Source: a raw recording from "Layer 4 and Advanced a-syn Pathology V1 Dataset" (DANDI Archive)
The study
Alpha-synuclein preformed fibrils, which seed Lewy-like aggregates, were injected into mouse primary visual cortex (V1). Neuronal calcium was then imaged in vivo to follow activity in layer 4 (3-6 months after injection) and, in another mouse line, at an advanced stage of pathology.

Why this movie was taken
It is one of many runs, spontaneous or with visual stimulation, collected across mice and ages; it was not chosen for what it shows. Live Scnn1a-Cre:GCaMP8s mouse 1271, V1, 5 months after injection; whether it received fibrils or was a control is not stated. The run is labelled DG, read as drifting gratings; stimulus times are not stored. Two-photon GCaMP8s, mainly in layer 4 excitatory neurons, brightens when they fire and does not label aggregates. Left: fluorescence. Right: dF/F of the same field against each pixel's 30th percentile in this clip, black 0% to white +92%; fine speckle is noise and embossed edges are tissue motion. The clip covers 59.6 s in 150 frames, 0.4 s apart, each averaging 4 raw frames (82-681 of 1500, 10 Hz). Frames were rigidly aligned (largest shift 5 px) and smoothed; bleaching is uncorrected. Scale unknown; the view may be rotated or mirrored.

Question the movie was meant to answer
Which cells, if any, change in calcium signal during the visual stimulation run, when, and are changes shared across the field?

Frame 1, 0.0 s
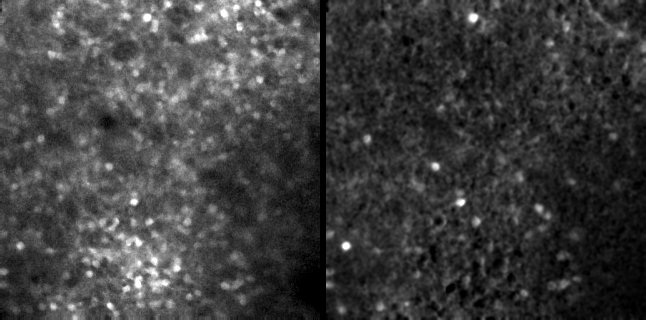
Layer 4 excitatory neurons are the main recipients of thalamic visual input to V1, and they pass it on to other layers, mostly layer 2/3. When one fires, calcium enters through voltage-gated channels and GCaMP8s brightens in its soma, then dims as calcium is pumped out and buffered. In mouse V1, drifting gratings typically drive only the neurons tuned to the current orientation and direction, and neighbouring cells often prefer different ones, so a response should look like scattered cells rather than a patch. Fibril-seeded alpha-synuclein could disturb this by altering synapses or excitability, but this animal's treatment is unknown and aggregates are not labelled.

At the start, activity is sparse. About five well-separated somata stand far above their own baselines, with several weaker ones, including an adjacent pair, while most of the population and the surrounding neuropil stay near baseline. The densely packed bright cells in the lower part of the tissue show little dF/F, so their brightness probably reflects high indicator expression or resting calcium rather than current firing. The round dark gaps are probably vessels. The active cells were already elevated when the clip opened, so neither the onset nor a link to a grating can be judged yet.

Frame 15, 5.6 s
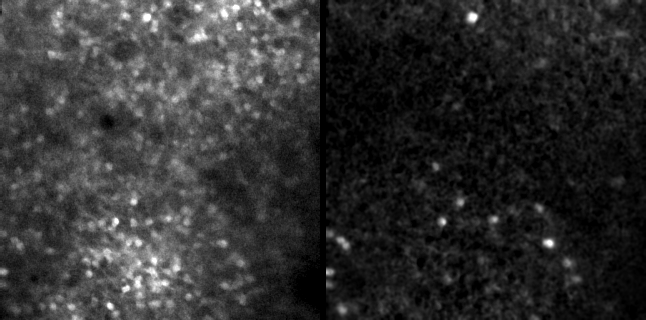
Activity passes from one sparse set of layer 4 neurons to another. Until about 3.6 s most of the initially active cells stay elevated, which implies continued firing. A close neighbour of the central cell and a cell at the left tissue edge join them by 2.0 s. By 4.8 s the mid-left cell has faded and the central cells are dimming, while a new neuron brightens nearby. By 5.6 s several others, mostly in the lower tissue, have risen, one strongly; the topmost cell stays bright throughout.

Neuropil signal also falls across most of the field by 5.6 s, probably because many axons and dendrites became less active together. So the dimming is partly shared, whereas the new activations are cell-specific. A grating change that recruits differently tuned cells would fit, as would stimulus offset or a shift in arousal, but stimulus times are missing. A small focus shift could contribute to both changes, though the dense cluster and vessel gaps remain recognisable.

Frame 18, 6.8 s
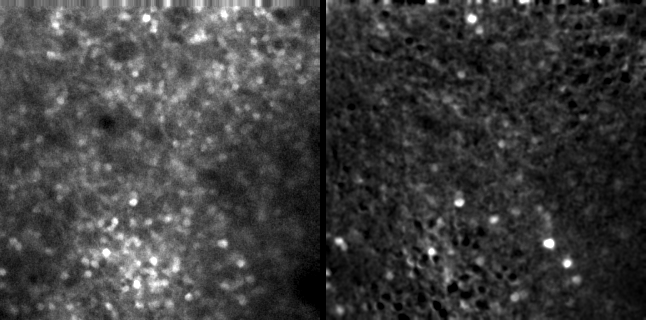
The sparse lower group of layer 4 neurons that began to activate by 5.6 s now sorts into cells that keep building and cells that drop out. The strongest cell on the right stays high, its lower neighbour climbs to a similar level by 6.8 s, and a cell above the dense cluster brightens steadily. Their calcium is probably accumulating because spikes arrive faster than it is cleared. Meanwhile, the cell just below and left of that one fades to near baseline, as does one above the strong right-hand cell, so neighbours still behave independently. The topmost cell remains elevated.

Neuropil signal partly recovers across the field, reversing some of the earlier dip. However, the tissue moves from about 6.0 s, and the dark, cell-sized pits among the densely packed neurons are displacement or focus artefacts, not silencing. The recovery, and a new bright soma in that cluster, are therefore less certain. The movement could accompany a change in behaviour and arousal, but neither was recorded here.

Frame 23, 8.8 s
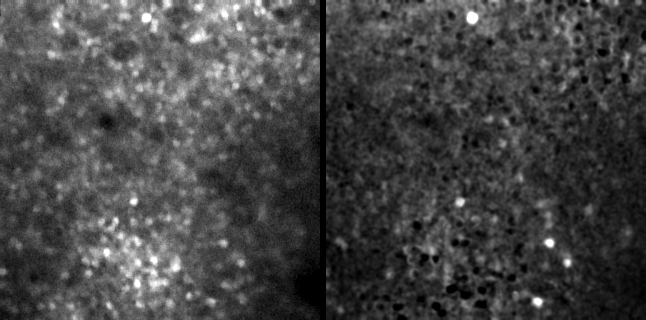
Layer 4 activity keeps turning over cell by cell. A neuron near the lower tissue edge, to the lower left of the active right-hand pair, is faint at 8.0 s and strong by 8.8 s, a fast rise that suggests a burst of spikes. Meanwhile, the cell near the left tissue edge dims gradually, and the weaker cell to the lower right of the one above the dense cluster drops to less than half its earlier contrast, as expected when calcium clearance outpaces firing. The topmost cell and the right-hand pair stay strongly raised, so the population does not switch as a unit.

The bright soma in the dense cluster, previously uncertain, stays bright at 8.4 s when the displacement pits have largely eased, so it was probably truly active. It is much dimmer by 8.8 s but still faintly distinct; pits return there and the neuropil around it brightens, so only part of that loss need be falling calcium. Neuropil brightens modestly across much of the field from 8.4 s. Shared network input is a possible cause, but so is tissue returning to focus.

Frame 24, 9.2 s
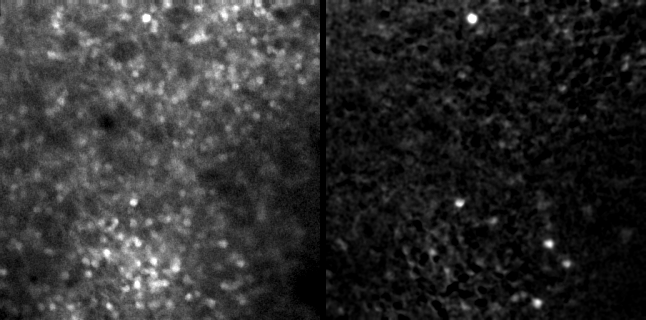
The shared neuropil signal collapses within 0.4 s while the most active layer 4 neurons keep their calcium high. Neuropil dF/F falls across nearly the whole field, reversing the rise noted from 8.4 s. The topmost cell, the cell above the dense cluster, the right-hand pair and the recently activated lower-edge neuron all still stand out. Continued spiking probably sustains them, though slow calcium clearance could carry their signal over so short a gap. The slight dimming of several may partly be lost neuropil light mixed into their signals.

GCaMP8s is fast enough for part of such a drop to be a synchronous fall in axonal and dendritic activity, for example as shared sensory or arousal-related input ends. However, the tissue also shifts slightly and embossed edges spread, so a focus change could account for much of it. Faint spots newly exposed against the darker neuropil are too weak to count as activations.

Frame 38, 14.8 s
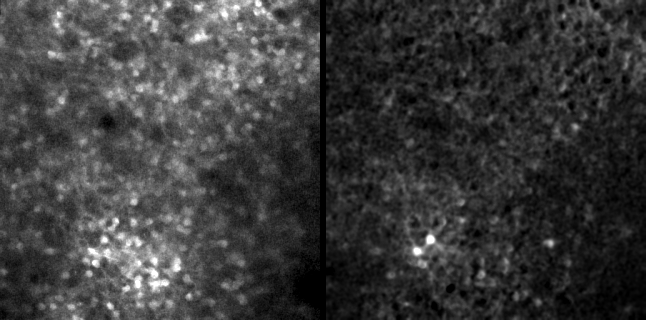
The earlier set of active layer 4 neurons winds down, then a new, tightly local group fires. The topmost cell stays high until about 11 s, loses roughly half its signal by 12.8 s and is near baseline only by 14.0 s, while the cell above the dense cluster fades more slowly. Declines over seconds suggest firing tapered off, since GCaMP8s itself decays faster. The right-hand pair also weakens. The lower-edge neuron dims, recovers around 12.0 s, then fades by 14.0 s, and a neuron just beside it brightens briefly at 10.0 s, so the cells do not act together.

Between 14.0 and 14.8 s, two neighbouring neurons in the dense cluster rise from near baseline to very bright, the upper one slightly ahead, probably through spike bursts. A weaker soma just below was already slightly raised. A straight strand and a local neuropil halo around the pair may be calcium-filled dendrites, though scattered light could contribute; a curved strand lies along the rim of another soma, one active around 5.6 s, and is less likely to be a dendrite. Shared input or mutual excitation could explain the joint firing, as could chance.

Neuropil rises briefly near 10.8 and 12.0 s, falls by 14.0 s and rises again broadly at 14.8 s, suggesting fluctuating shared input, but residual motion persists.

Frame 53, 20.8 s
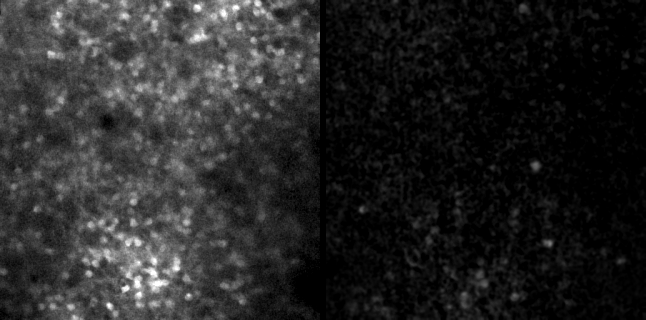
The locally active group in the dense cluster winds down one neuron at a time, while activity continues elsewhere in layer 4. The upper of the two bursting neighbours dims between 16.0 and 16.8 s, brightens again briefly at 17.2 s and stays moderately raised until about 19 s. Its partner stays very bright until 17.2 s, then falls to about a third of its peak by 18.8 s. A third soma beside them is briefly raised, strongest around 15.6 s. Shared input may have started the pair together, but their different decays, and the upper cell's second rise, suggest that each soon followed its own firing. The curved strand fills out into a rounded soma by 15.6 s, so it was probably the edge of another activating neuron rather than a dendrite of the pair.

The stronger right-hand cell brightens again by 16.0 s, fades by 18.8 s and partly recovers. Above it, a neuron bordering the dim tissue is already raised at 16.0 s, weakens, then peaks at 20.0 s, probably from renewed spiking.

Neuropil rises by 16.0 s, falls by 17.6 s, rises again at 20.0 s and collapses by 20.8 s. Withdrawal of shared input is plausible, but motion at 20.0 s makes that last swing uncertain.

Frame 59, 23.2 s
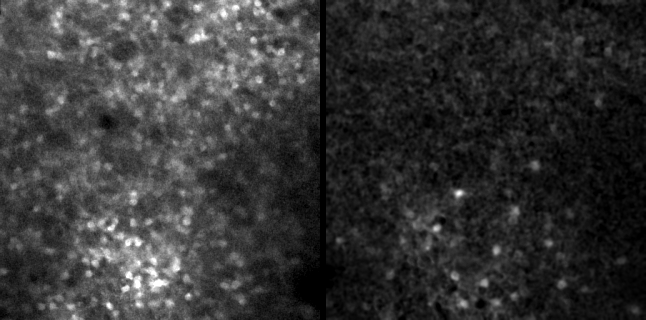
Sparse layer 4 firing restarts after the 20.8 s lull, cell by cell at first and then more broadly. A neuron midway between the dense cluster and the dim tissue builds from 21.2 s to about 22.0 s and stays raised, while the cell bordering the dim tissue fades until 22.8 s and partly recovers. Just above the cluster, one soma rises by 22.0 s and fades by 23.2 s. Its immediate neighbour appears at 22.8 s and becomes the brightest cell at 23.2 s. Another soma, to the right of the cluster, rises within the last 0.4 s, so spike bursts are likely in both.

Neuropil rises from 22.8 s across the field, with a stronger haze over the cluster's upper left. Shared input arriving with the new firing is plausible, but fresh dark pits there show that the tissue shifted or changed focus. The bright soma beside one pit may therefore be displacement, and some of the neighbour's sharp rise could be refocusing.

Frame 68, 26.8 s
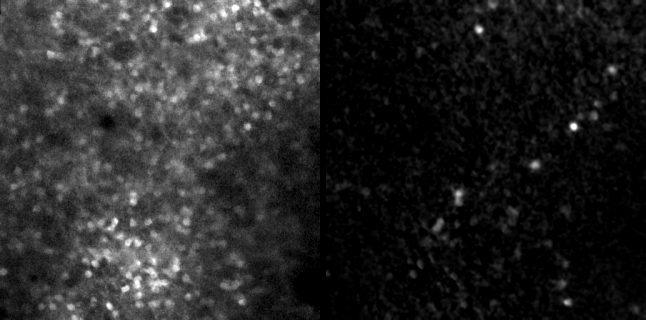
Layer 4 firing shifts out of the dense cluster to scattered neurons elsewhere. Along the border of the dim tissue, one cell is raised throughout and strengthens by 25.6 s. A neuron farther along that border is faint at 25.6 s but among the brightest by 26.4 s, as is another near the upper edge, so both probably fired spike bursts. A weaker cell at upper right also rises. Meanwhile, a soma right of the cluster peaks around 25.6 s and is near baseline by 26.4 s. The adjacent pair above the cluster dims by 24.0 s, then recovers from 26.4 s, suggesting renewed firing.

Neuropil rises broadly at 24.4-24.8 s, collapses by 25.6 s, partly returns at 26.4 s and collapses again by 26.8 s. The new cells stay bright through that last drop, so their activity is not just neuropil contamination. Fluctuating shared input is possible, but focus changes remain an alternative. The soma beside the pit disappears by 24.0 s, consistent with displacement.

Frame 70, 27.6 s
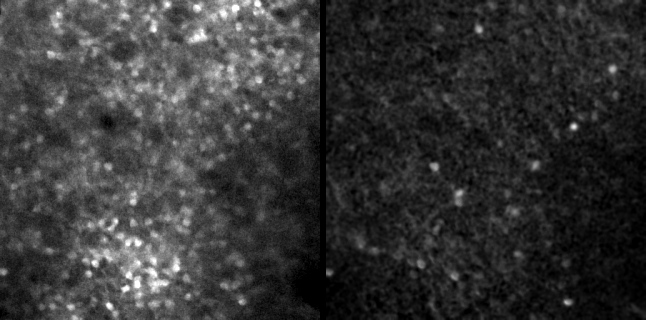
Layer 4 recruits another isolated neuron while several cells in the previous set begin to wind down. A soma to the upper left of the adjacent pair above the dense cluster is near baseline at 26.8 s, faint at 27.2 s and among the brightest by 27.6 s. It also emerges in the raw fluorescence with no dark pit beside it, so a spike burst is more likely than displacement. Weaker somata brighten along the cluster's left and lower-left margin, but some could be refocused cells.

The neurons bordering the dim tissue and near the upper edge lose signal while the neuropil around them rises. Added neuropil light would brighten them, so their firing has probably slowed. The adjacent pair persists, its upper cell slightly dimmer.

Neuropil recovers in two steps across the whole field: raw fluorescence climbs by roughly 10% in every region, the dim tissue included. Shared input could be returning, although a focus change remains possible.

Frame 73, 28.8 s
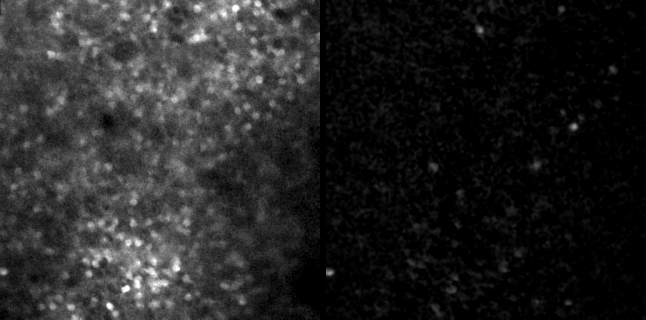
Layer 4 activity contracts to a few persistent neurons as the shared neuropil signal is lost. Neuropil rises slightly at 28.0 s, falls by 28.4 s and nearly vanishes by 28.8 s. Shared excitatory input may be ending, but motion at 28.0 s leaves a focus change possible.

The upper-edge neuron brightens again at 28.0 s and still stands out at 28.4 s after neuropil falls, so it probably fired again before dimming; its slowing, inferred in the last note, was therefore only brief. The adjacent pair above the dense cluster fades to near baseline, starting while neuropil is still high, so its decline is not just lost background. The recently recruited soma to its upper left and a neuron near the lower edge also dim.

The strongest cell bordering the dim tissue outlasts them. A soma at the lower-left tissue edge rises at 28.0 s and stays raised, suggesting new firing, though displacement across the field edge could contribute.

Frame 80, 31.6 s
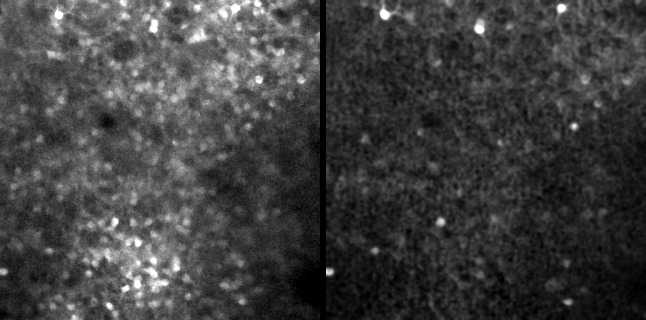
Layer 4 falls almost silent, then restarts in individual neurons before the main shared rise in neuropil. Until 29.6 s only a few cells remain raised, including the one bordering the dim tissue, which weakens, and the soma at the lower-left edge. That soma persists through the lull in neuropil, so displacement now explains it less well than firing.

From 30.0 s a soma just above the dense cluster and one near the upper edge rise as neuropil lifts only weakly; the latter becomes very bright by 31.2 s. An upper-left neuron jumps from faint to very bright between 30.8 and 31.2 s, and one at the upper right follows by 31.6 s. These steep rises suggest spike bursts. Thin processes light up beside these three upper cells, probably dendrites filling with calcium.

Neuropil rises unevenly, dips at 30.8 s, then climbs by roughly 10-20% everywhere by 31.6 s. Even the dark vessel gap gains light in the raw fluorescence, so part of this signal is scattered or out-of-focus glow from neighbouring tissue. Shared excitatory input is plausible and the staggered onsets could reflect different tuning or thresholds, but a grating trigger cannot be tested.

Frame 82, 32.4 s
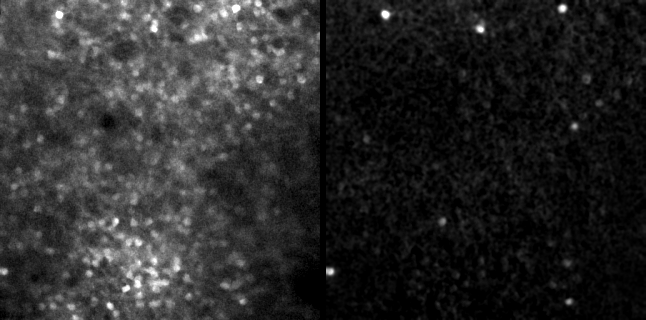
Layer 4 loses its shared neuropil signal again while the neurons that fired most strongly hold their calcium. Neuropil dF/F falls in two steps, at 32.0 and 32.4 s, across the whole field, including the upper right where it had risen most. Few embossed edges or dark pits accompany this drop, so a real fall in axonal and dendritic activity is more plausible here than in several earlier collapses, although a change in focal depth is not excluded.

The three upper neurons and the lower-left edge soma remain bright, through continued spiking or calcium not yet cleared. The thin processes beside the upper cells fade well before their somata. Fine dendrites generally clear calcium faster because of their high surface-to-volume ratio, so this fits, but defocus could also hide them.

The soma just above the dense cluster stays bright at 32.0 s as neuropil falls, then dims sharply, so its firing probably stopped. The neuron bordering the dim tissue weakens only modestly.

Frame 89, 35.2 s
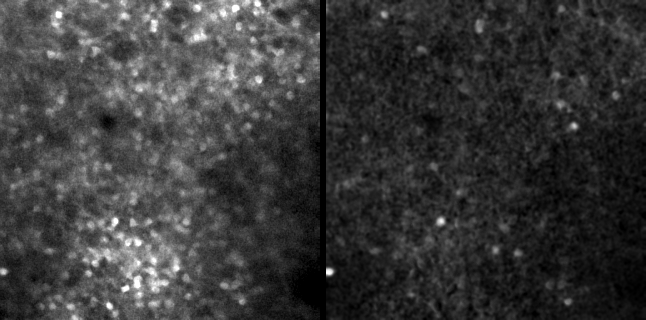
Layer 4 passes through another lull, and individual neurons restart before the shared signal returns. The three upper neurons wind down: the middle one dims clearly by 32.8 s, the outer two fade more slowly, and all are weak by 34.4 s. Declines over 1-2 s probably reflect tapering spikes as well as calcium clearance. Between the upper-left and middle cells, another neuron flashes to very bright at 34.0 s and has lost more than half its signal by 34.4 s. It brightens sharply in raw fluorescence too, with no field-wide displacement, so a brief spike burst is likely.

The soma just above the dense cluster reaches near baseline by 32.8-33.2 s, reappears faintly at 33.6 s and is very bright by 34.4 s, so it probably fired again with only a slight neuropil rise. The lower-left edge soma dims to 33.2 s, then brightens again. Distortion in the cluster at 34.4 s makes weaker spots there doubtful, but a soma to its right persists.

By 35.2 s neuropil rises broadly and the neuron bordering the dim tissue brightens again. This is the latest of a series of shared peaks, at about 16.0, 20.0, 24.4, 28.0, 31.6 and 35.2 s, spaced roughly 4 s apart. A regularly repeated visual stimulus would give such a cycle, and neuropil in other V1 recordings follows gratings more reliably than single somata [PMC5519560], but stimulus times are missing here.

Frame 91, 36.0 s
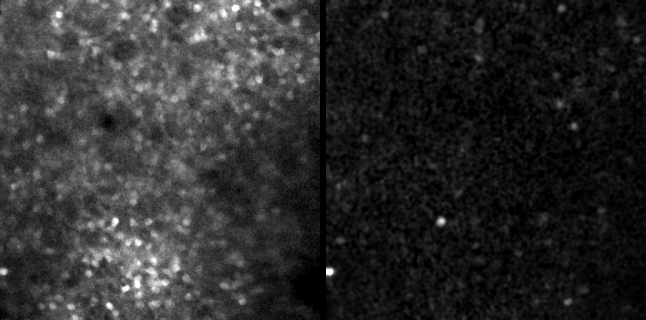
Layer 4's shared activity lasts less than about a second this time, leaving two neurons whose calcium hardly follows it. Neuropil dF/F eases over the dense cluster by 35.6 s, then collapses across the whole field by 36.0 s. Few embossed edges accompany that last step, so a brief shared input ending is plausible, although a return to a different focal depth is not excluded.

The soma just above the cluster fired before this neuropil rise and stays almost as bright after it, and the lower-left edge soma is also unchanged. The latter has been raised for about 8 s, far longer than one GCaMP8s transient, so repeated spiking probably maintains it; this alone says nothing about pathology.

The cell bordering the dim tissue and its weaker neighbours fade with the neuropil, so part of their loss may be background light. Two somata at the cluster's right dim earlier, mostly by 35.6 s, probably because their firing stopped, though easing distortion there could contribute.

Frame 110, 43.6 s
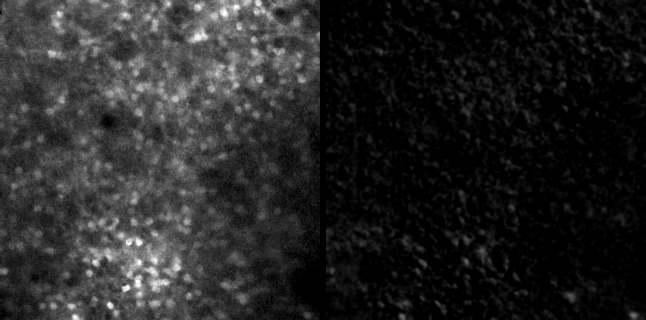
Somatic firing in layer 4 winds down into one of its quietest periods in the clip, with only brief, isolated events on the way. The soma just above the dense cluster weakens by 37.2 s, is bright again at 38.0-38.4 s with a weaker neighbour to its upper right, and is lost by 39.6 s. This second rise comes with a brief broad neuropil rise at 38.0 s, about 4 s after the cell's previous onset, so the same recurring input could have driven it, though motion at 37.6-38.4 s may distort its size. The cell still stands out at 38.8 s, when neuropil has gone. The lower-left edge soma instead weakens progressively, so its long firing episode is probably tapering off. The cell bordering the dim tissue stays raised until 38.4 s, then fades.

Neuropil rises across the field at 40.0-40.8 s. During this pulse a neuron at the lower tissue edge begins to brighten, peaks at 41.2 s as neuropil collapses, and dims by 42.4 s, so it was probably recruited by the pulse and held its calcium beyond it; motion at 40.8 s and its place at the edge leave some doubt. Few other somata join. Against the slowly dimming field the 40 s pulse is nearly as large as earlier ones, so shared input probably continues while fewer somata fire. The widespread texture at 43.6 s is embossed by motion, so it does not show renewed population firing.

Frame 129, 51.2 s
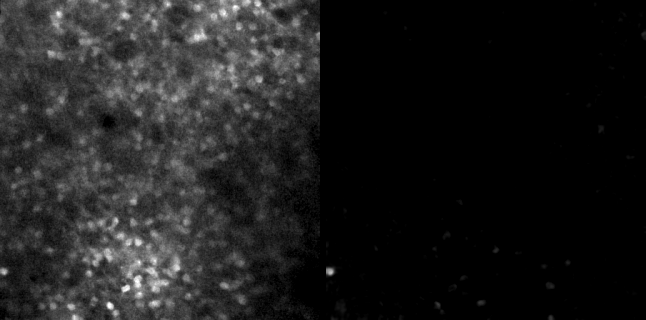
Somatic firing in layer 4 stays sparse, with a few neurons firing briefly, while shared neuropil swings continue. In dF/F these swings look weak because the whole field has dimmed by about a fifth since the start, probably through bleaching; against that drift, pulses near 44.4, 48.0 and 50.8 s still reach 5-7%. One is regional: from 45.6 to 47.2 s fluorescence climbs most at the upper right and in the dim tissue and hardly at all in the dense cluster, which could reflect input reaching only part of V1, though tilt or focus changes are also possible.

A neuron at the lower tissue edge is bright at 46.0 s, weakens, brightens again around 47.2-48.0 s and fades by 50.0 s, suggesting repeated spiking. A neuron at the upper right stands out at 46.4 s while neuropil is at a trough, so it probably fired without a visible shared rise. Two somata close together above mid-field rise weakly with the 47.2 s haze and reappear faintly at 50.0 s, so the pair is probably active.

The lower-left edge soma, apparently the one that fired persistently before, rises at 49.6 s with little neuropil change, peaks with the shared pulse at 50.8 s, and stays bright at 51.2 s after neuropil collapses. Its firing may therefore begin on its own and be boosted by shared input, though edge displacement could contribute.

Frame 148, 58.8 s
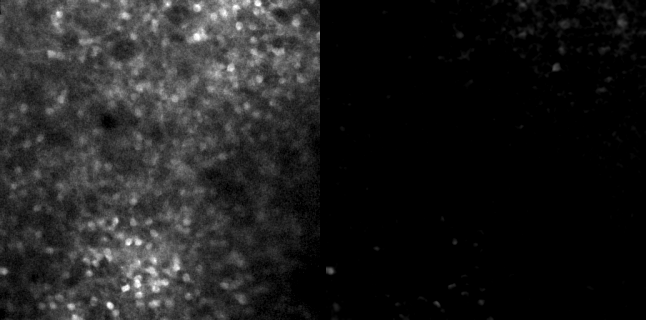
Layer 4 stays in the same low-firing regime, with only a few somata joining each shared neuropil pulse. Neuropil is raised across most of the field at 52.4 and 55.2 s and low again at 54.0 and 56.8 s. In dF/F these pulses look faint because the field has dimmed, but each is about 10% above the drifting level, as large as many earlier ones, so the shared signal persists while somatic firing has thinned. The first pulse comes with scattered raised cells. The second comes with the soma at the dense cluster's upper margin, apparently the one that fired repeatedly between 30 and 39 s, which is lost by 56.4 s. Brief shared excitation that brings only a few neurons to threshold would fit, though focus changes could lift the whole field too.

At 57.6 s neuropil again rises widely, most in the dense cluster, where weak somata appear. At 58.8 s a truly regional rise follows at the upper right, and one neuron there also brightens in raw fluorescence, so it probably fired. The lower-left edge soma weakens after 51.2 s, is almost lost at 57.2-57.6 s and partly recovers by 58.0 s, suggesting renewed spiking, with edge displacement still possible.

Over the clip, soma firing has been sparse and staggered while neuropil rose and fell together about every 4 s. A repeating stimulus would explain that timing, but without stimulus times no peak can be assigned to a grating.

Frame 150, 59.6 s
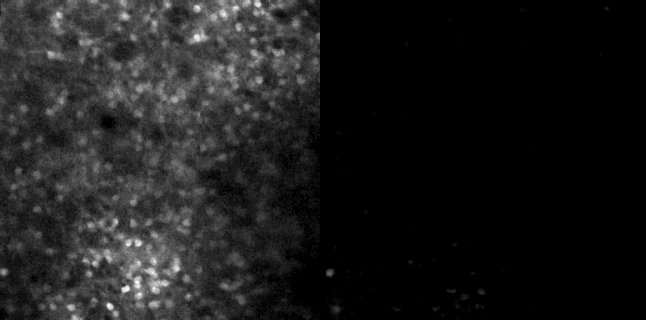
Layer 4 ends the clip nearly silent, as the regional activity at the upper right proves to be brief. By 59.2 s the neuropil haze there is gone, and the neuron that had brightened within it loses most of its signal in both dF/F and raw fluorescence, while other nearby somata keep their raw brightness. One or a few spikes followed by calcium clearance would fit, since GCaMP8s can decay substantially within 0.4 s. The haze and the soma fading together suggest that local input ended, although a slight focus change could contribute: fine embossed texture at 59.2 s shows that the tissue moved.

The lower-left edge soma stays raised and is now the strongest cell, so its renewed firing probably continues without visible neuropil support. A faint soma below it and a few weak spots at the lower right of the dense cluster also stand out at 59.6 s, but several are crescent-shaped, so displacement is as likely as firing.

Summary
Layer 4 excitatory neurons relay thalamic visual input. GCaMP8s reports their spiking as somatic calcium rises, while neuropil signal pools axons and dendrites. About five somata were strongly active at 0.0 s, and their activity gave way to other sparse sets from 4.8 s. Two neighbours in the dense cluster fired together by 14.8 s but faded separately by about 19 s. Scattered neurons followed at 26.4-27.6 s, then a near-silent lull at 28.8-29.6 s. Three upper neurons fired steeply by 31.2-31.6 s and faded by 34.4 s, and another near them flashed at 34.0 s. One soma above the cluster refired by 34.4 s, before the main neuropil rise, and it and the lower-left edge soma outlasted the neuropil fall at 36.0 s. From about 41 s somatic firing was mostly weak and brief. Neuropil rose and fell together across the field about every 4 s. Its late pulses look faint in dF/F mainly because fluorescence fell by about a fifth everywhere, probably through bleaching; against that drift they were still up to 10%. So shared input probably continued while fewer somata fired, though a slow focus drift could also hide cells.

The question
The movie answers this partly. Individual cells clearly change: five at 0.0 s, the clustered pair at 14.8 s, scattered neurons at 27.6 s, three upper neurons at 31.2-31.6 s, and two persistent somata at 36.0 s. Strong somatic changes are sparse and staggered rather than field-wide. Neuropil changes are shared: peaks near 16.0, 20.0, 24.4, 28.0, 31.6, 35.2, 40.4, 44.4, 48.0 and 52.4 s fit a 4.0 s cycle, weaker at the end. Another grating run from this mouse shows the same 4.0 s rhythm; its spontaneous run, from two months earlier, does not, and grating runs from three other mice show none clearly. A repeated stimulus is therefore a plausible cause, and V1 neuropil is known to follow gratings more reliably than nearby somata [PMC5519560]. Without stimulus times, stimulus-linked movement or a focus change is not excluded, and no single cell can be called a grating response. With treatment unstated and aggregates unlabelled, the movie shows nothing about alpha-synuclein's effect.

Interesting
1. The field follows a regular 4 s cycle while most somata do not follow every cycle. Weak shared drive that brings only tuned neurons to threshold would fit. Confidence in the rhythm is high and in a visual cause moderate; test by aligning neuropil and somata to the stimulus log and movement, and by repeating with a blank screen.

2. The same neurons return. The lower-left edge soma is active at about 1.6-5, 28-38 and 50-53 s, sometimes with little neuropil support. Onsets of the soma above the cluster near 30, 34 and 38 s lie about one cycle apart. Repeated gratings, recurring spontaneous ensembles, intrinsic excitability or abnormal activity could explain this; edge displacement is a caveat for the first cell. Confidence is moderate. Test with recentred, tracked traces and stimulus logs, then compare fibril and control mice with aggregate staining; in somatosensory cortex, fibril seeding raised transient size and network correlation [PMC8643497].

3. The neighbouring pair at 14.8 s starts together but decays separately. Common input or local coupling could contribute, but a single event may be chance. Confidence is low; test for repeated coactivation and use single-cell optogenetic stimulation.

